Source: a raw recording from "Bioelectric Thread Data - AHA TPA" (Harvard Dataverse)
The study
Fibrin threads seeded with human iPSC-derived cardiomyocytes (WTC-GCaMP6f) and 5% cardiac fibroblasts are meant to carry excitation between pieces of heart tissue. The collection compares electrical and calcium behaviour across fabrication conditions; RPMI/B27 culture is inferred from file names.

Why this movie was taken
It is one of several trials on one thread, unpaced or paced at 0.5-2 Hz, so trials are not independent. Here pacing is 1 Hz: 8 trigger pulses, first at 0.29 s, then every 1.000 s; pacing site logged as "top right". A pulse does not imply a response. Four panels show one field. Top: voltage dye (di-4-ANEPPS), raw left, -dF/F (0-2%) right; dominated by motion and vibration, not a reliable voltage readout. Bottom: GCaMP6f, raw left, dF/F (0-21.2%) right, brighter = higher calcium. Channel identities are inferred. Change runs black-purple-orange-pale yellow against a running baseline (2 s top, 4 s bottom), lightly smoothed, damped in dim areas. 409 frames of 20 ms (averaged from 1 ms), 0-8.18 s, whole recording; 60 µm per original pixel, enlarged 2x. Motion is uncorrected: edge flicker may be movement, glow beside tissue scattered light. Use of a contraction blocker is not recorded.

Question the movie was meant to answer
Does calcium in the thread change over time, where, and with what relation to the stimuli?

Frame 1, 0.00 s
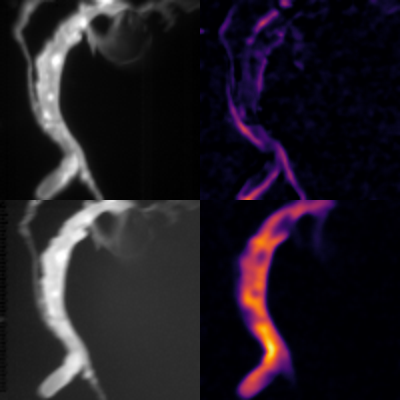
The tissue is a fibrin thread seeded with human iPSC-derived cardiomyocytes and a few fibroblasts, intended to carry excitation between pieces of heart tissue. In cardiomyocytes generally, an action potential opens L-type calcium channels, calcium entry triggers further release from the sarcoplasmic reticulum, and the rise drives contraction until SERCA and the sodium-calcium exchanger clear it. Gap junctions pass the excitation from cell to cell. Pacing at 1 Hz now tests whether the thread follows each pulse, and where.

The cardiomyocytes already hold raised calcium 0.29 s before the first logged pulse: GCaMP6f is above its baseline along nearly the whole thread and highest at the narrowing just above the fork. That pulse cannot have caused this. A beat evoked before recording began is likelier than a spontaneous one, because each of two unpaced trials of this thread shows only one beat in 8 s; a single frame cannot show whether calcium is rising or falling, or where the beat started.

The signal is uneven. Two small spots that are bright in the raw image change less than their surroundings, perhaps because dead cells or debris there add steady fluorescence. The thin side strand shows almost no calcium change, so it may hold few cells or cells this beat does not reach, although damping in dim areas could hide weak activity. The edge-shaped voltage-dye signal suggests movement, not membrane potential.

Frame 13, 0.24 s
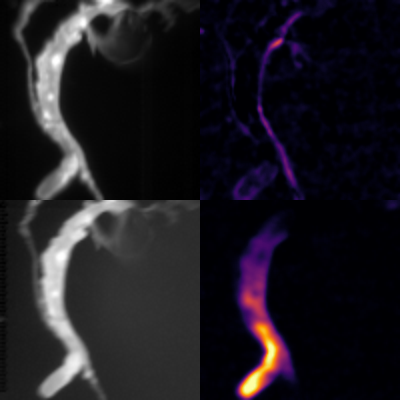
The beat seen at the start is now ending in the upper thread while it reaches its peak in the thick lower branch, all before the first logged pulse at 0.29 s. GCaMP6f fades first at the upper end and then down the main thread, so these cardiomyocytes are probably clearing calcium through SERCA and the sodium-calcium exchanger. Meanwhile the thick branch roughly doubles its signal, mostly within the first 0.16 s, and the narrowing above the fork stays high.

Rising calcium below while it falls above suggests that the lower cells were activated later, as if excitation travelled from the upper thread into the branch. Slower calcium release and removal in the lower cells could produce part of the same pattern, and the onset was not recorded, so neither origin nor speed can be fixed.

Far from the thread, a small patch in the dim loose tissue begins its own transient at about 0.02 s and is still raised at 0.24 s. It starts while the neighbouring upper end is already clearing calcium, so these few cells are probably not driven by the thread.

The voltage-dye signal shifts from the outer to the inner edge of the thread, which fits the tissue moving sideways, perhaps as the upper part relaxes.

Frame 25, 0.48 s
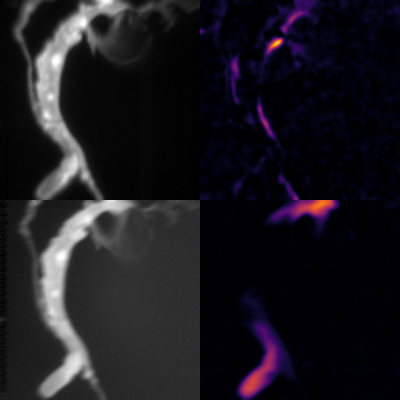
Cardiomyocytes at the upper end of the thread start a new calcium transient while those below are still clearing the last one. GCaMP6f is still at baseline there at 0.32 s, rises visibly by 0.36 s and then spreads down into the upper thread. The start, within about 70 ms of the 0.29 s pulse and at the end nearest the logged pacing site, fits cells captured by the stimulus and recruiting neighbours, probably through gap junctions. One pulse alone cannot exclude coincidence, but in two unpaced trials of this thread the only beat began just above the narrowing and reached the upper end last, so a start here is unlike its own rhythm.

The visible front advances a little over 1 mm in 0.12 s, about 1 cm/s, taking 60 µm per original pixel (about double if the logged 12 mm field spans the view). That edge depends on signal strength and need not mark electrical activation.

The earlier transient fades from above downward, and the thick branch, now also declining, retains most of it. The upper cells had already returned to their running baseline and could respond again. Whether the lower cells have recovered enough to fire depends on when the new wave reaches them.

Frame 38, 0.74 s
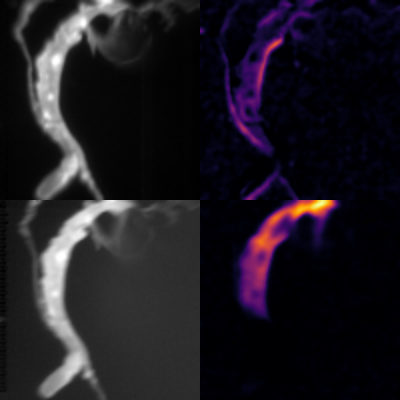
The cardiomyocytes pass the new calcium wave down the upper thread to just above the narrowing at a fairly steady pace, with no visible block so far. GCaMP6f rises in sequence from the upper end, supporting cell-to-cell recruitment rather than simultaneous capture. The front moves at roughly centimetres per second, slow for cardiac tissue, perhaps because coupling is weak or the cells are immature. The upper end brightens further, then levels off without yet falling, so early and late cells share a long transient.

The thick branch meanwhile returns almost to baseline. The front therefore runs into cells that have already cleared most of their calcium, which favours further conduction but does not prove electrical recovery. The top-to-bottom order also strengthens the view that the branch lagged in the previous beat because it was activated later.

The voltage-dye signal shows edges plus a diffuse signal inside the thread, reaching slightly beyond the calcium front. Depolarization leading calcium could contribute, but contraction pulling on the tissue below could look the same.

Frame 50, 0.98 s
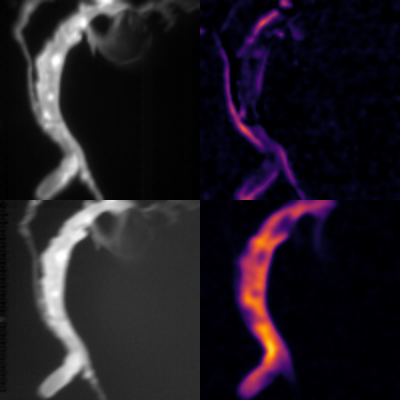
The cardiomyocytes carry the calcium wave through the narrowing and past the fork into the thick branch, so one wave has now crossed the thread from top to bottom. GCaMP6f reaches the fork by about 0.86 s and the far visible part of the branch by 0.98 s, still at about 1.2 cm/s at 60 µm per original pixel (2.4 cm/s if the 12 mm field spans the view). Either is slow beside the roughly 20 cm/s reported for human iPSC-cardiomyocyte sheets [PMC6610482]. The narrowing and fork cause no obvious delay, so coupling there is probably sufficient to excite the cells beyond. The thin lower strand shows only weak, short-reaching signal, perhaps because it holds few cells.

The narrowing becomes brightest while the upper end declines, so early cells are already clearing calcium as the last ones load it. This state resembles 0.00 s, about one second earlier. A previous wave with the same route and timing fits unrecorded pacing. A spontaneous rhythm is unlikely, since the unpaced trials show one beat in 8 s, starting just above the narrowing and spreading both ways.

A diffuse voltage-dye signal enters the branch around 0.86-0.90 s, before calcium fills it. Depolarization leading calcium becomes more plausible, though pulling from above still could explain it.

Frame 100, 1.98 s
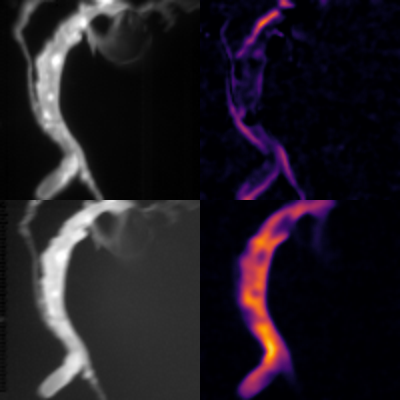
The cardiomyocytes repeat the whole cycle: they finish one calcium wave, return to their running baseline and conduct a second along the same route. In the thick branch, GCaMP6f keeps rising after 0.98 s, stays high until about 1.32 s and is nearly gone by 1.64 s. The upper end, at baseline at 1.32 s, is bright by 1.48 s, soon after the 1.29 s pulse, and the new wave refills the branch by 1.98 s.

Calcium at 1.98 s almost matches 0.98 s, down to the same weak spots, so release and clearance repeat with no visible alternans. That baseline need not be full rest: in a 0.5 Hz trial of this thread, 12-23% of the calcium signal remained 0.9 s after the local upstroke, so at 1 Hz each wave probably arrives before calcium is completely cleared. Two pulses followed by two waves strengthen the case for 1:1 capture. The wave at 0.00 s fits the same timing, so earlier, unlogged pacing is by far the likelier source.

Diffuse voltage-dye signal leaves the branch by 1.32 s while calcium is still high, as repolarization preceding calcium clearance would, but motion could mimic this.

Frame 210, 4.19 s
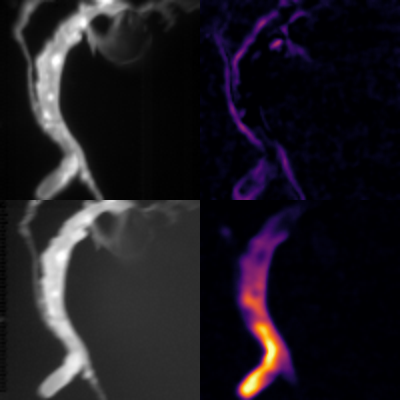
The cardiomyocytes keep conducting one calcium wave per pulse over about two more cycles, without visible fatigue. After the 3.29 s pulse, GCaMP6f rises at the upper end by 3.45 s, reaches the narrowing around 3.83 s and enters the thick branch at 3.95 s. The state at 4.19 s closely matches 3.21 s, one period earlier, so 1:1 capture looks stable. Its difference from 1.98 s is mostly a later phase: the upper cells have nearly cleared their calcium while the branch is near its peak.

The upper end and the branch each stay raised for roughly 0.7-0.8 s, so the branch's lag now looks like late activation rather than slower calcium handling. Its stronger GCaMP6f change may mean larger release, denser cardiomyocytes or less steady background.

Each new wave starts before the branch has cleared the last one, yet travel time lets the branch recover first.

A small patch on the side strand fires on its own: its calcium climbs sharply from about 4.0 s and is at its peak at 4.19 s, without the strand shifting. It comes 0.7 s after the pulse and did not occur with the earlier ones, so a few cardiomyocytes there are probably active spontaneously and poorly coupled to the thread.

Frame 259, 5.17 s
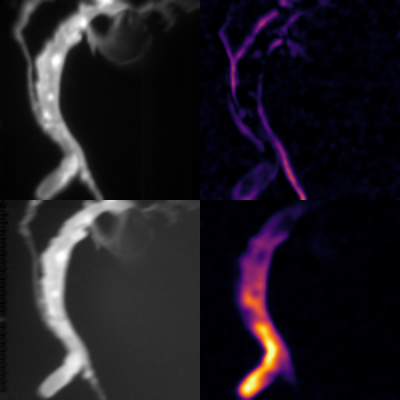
The cardiomyocytes conduct one more calcium wave after the 4.29 s pulse and arrive back at almost the same state as at 4.19 s, so 1:1 following holds over another beat with no visible fatigue or alternans. GCaMP6f is still at baseline at the upper end at 4.35 s, bright there by 4.51 s, past mid-thread at 4.69 s, nearly at the fork at 4.85 s and in the thick branch by 5.01 s. The fork is reached about 0.56 s after the pulse, much as in the first paced wave, so conduction has not visibly slowed and coupling is probably stable.

At 4.51 s, resting cells separate the new wave from the fading branch, showing that the middle recovers before it is reached.

The side-strand patch fades slowly to baseline by about 4.8 s, the time course of a calcium transient, and does not fire with this beat. The distant patch in the loose tissue, last active at the start, fires again from about 4.25 s, just before the pulse, and fades by 5.0 s. Both behave like small groups of cells with their own slow or irregular rhythm, isolated from the paced thread.

The voltage-dye edges also differ from 4.19 s although calcium matches, suggesting motion partly independent of the beat.

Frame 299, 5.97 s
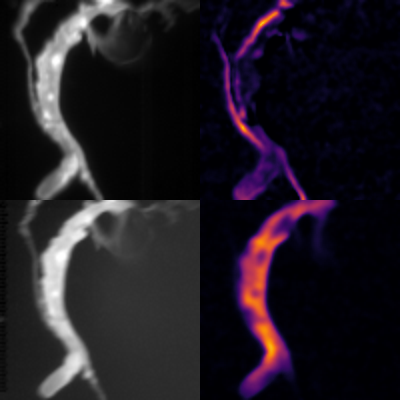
The cardiomyocytes clear the previous beat and conduct the wave that follows the 5.29 s pulse, so 1:1 following continues. The upper end is at baseline at 5.31 s and bright by 5.43 s. GCaMP6f then reaches mid-thread by 5.71 s and the narrowing by 5.83 s, and is filling the branch at 5.97 s. Calcium 0.68 s after this pulse resembles the same phase of the first paced wave (0.98 s), again without visible slowing or alternans; the difference from 5.17 s is only phase.

The wave needs just under 0.6 s to cross the visible thread, less than the 0.7-0.8 s each cell group stays raised. That explains why nearly the whole thread is active now although its cells fired in sequence.

Diffuse voltage-dye signal nears the fork at 5.83 s and occupies the branch at 5.97 s while calcium there is still low. This recurring lead fits depolarization, but beat-locked pulling remains possible. Weak GCaMP6f signal in loose tissue beside the upper end may be a few cells or scattered light.

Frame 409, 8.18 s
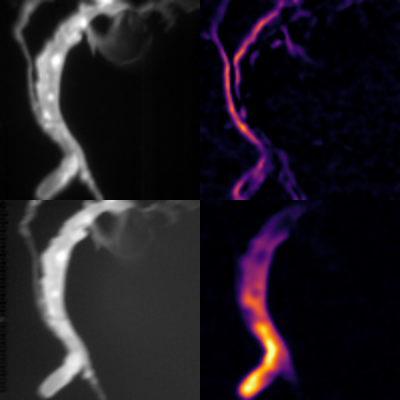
The cardiomyocytes conduct a wave after the last pulse, at 7.29 s, and finish the recording with the thick branch near its calcium peak while the upper end has almost cleared. GCaMP6f is at baseline at the upper end at 7.32 s, bright there by 7.44 s, at mid-thread by 7.70 s and near the fork by 7.94 s, so timing and route are unchanged. Calcium at 8.18 s nearly repeats 7.20 s, the same phase after the 6.29 s pulse, again without visible fatigue or alternans.

So calcium travels from the upper end into the branch, locked to the pulses at a constant delay. This fits 1:1 capture with stable coupling and repeatable calcium cycling. Unpaced, the same thread beat only once in 8 s in each of two trials, from just above the narrowing, so the regular top-down rhythm here almost certainly comes from the stimuli. Recording stops before another beat would be due, so it does not show what the thread does when pacing ends.

The diffuse voltage-dye signal enters the branch again near 6.9 and 7.9 s, about 0.03 s before calcium rises there, and is weaker and more edge-like late in each beat, at 7.20 and 8.18 s. A lead on every beat favours depolarization, although uncorrected movement still prevents a firm reading.

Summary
Cardiomyocytes in the fibrin thread relay excitation, probably through gap junctions, and each then raises and clears its own calcium. A beat is already under way at 0.00 s, before the first logged pulse (0.29 s), and fades from above downward. GCaMP6f then rises at the upper end by 0.36 s, travels down past the narrowing, reaches the fork near 0.86 s and has entered the thick branch by 0.98 s. The speed is about 1.2 cm/s at 60 µm per original pixel, or 2.4 cm/s if the logged 12 mm field spans the view. The upper cells clear their calcium while the branch is still loading, so the whole thread looks active although its cells were recruited in sequence.

The kymograph across the narrowing shows this repeating about every second: one earlier wave, then eight waves for eight pulses, with no visible dropped beat, alternans or slowing. Calcium at 5.17 s and 8.18 s, both about 0.89 s after a pulse, is nearly identical, so release and removal repeat beat by beat. The running baseline hides the true resting level, and the 0.5 Hz trial, where 12-23% of the signal remains 0.9 s after the upstroke, suggests incomplete clearance at 1 Hz. The voltage-dye signal inside the thread leads calcium by about 0.03-0.06 s on each beat, as depolarization would, but movement prevents a firm reading.

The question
The movie answers clearly that calcium changes, and where. It rises and falls along the main thread and thick branch, starting at the upper end near the logged pacing site (0.48 s) and ending in the branch (5.17 s, 8.18 s). The side strand does not follow the pulses, but one patch on it fires once (4.0-4.8 s), and a distant patch fires twice (0.02 s and 4.25 s). The thin lower strand shows only a weak, short-reaching response.

The relation to the stimuli is well supported. Each of eight pulses is followed by one wave at a constant delay, and four pulses at 0.5 Hz gave four waves. Two unpaced trials each showed one beat in 8 s, beginning just above the narrowing and reaching the upper end last. The wave at 0.00 s has the paced direction and falls exactly one period before the first paced wave, so pacing before the recording is its likeliest cause. Electrical conduction is still inferred from calcium, and all trials come from one thread.

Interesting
1. A few cells beside the thread fire out of step with it. Their signals rise quickly and decay over 0.5-0.8 s without visible displacement, so they are probably isolated cardiomyocytes with weak or no coupling to the paced tissue. I am fairly sure that the calcium events are real, less sure of the cell type. Stain these patches for cardiomyocyte markers and connexin-43, and record longer.

2. The wave crosses the narrowing and fork without visible delay despite slow conduction. In human iPSC-cardiomyocyte sheets, a narrow-to-wide step conducted 1:1 at lower rates and failed only as pacing became faster [PMC6610482]. Coupling may be sufficient here, or the geometry mild. I am fairly sure that no large delay occurs, but unsure why. Partly block gap junctions and map voltage with motion suppressed.

3. The transient lasts about 0.7-0.8 s, longer than the cycle at 1.8 Hz (0.56 s). In the 1.8 Hz trial the thread first answered every second pulse, later lost one wave partway down, then followed each pulse with slower conduction and calcium that no longer fell to its earlier floor. Recovery time therefore probably sets the upper rate. I am moderately sure, from one thread. Compare several threads and measure recovery with premature pulses.

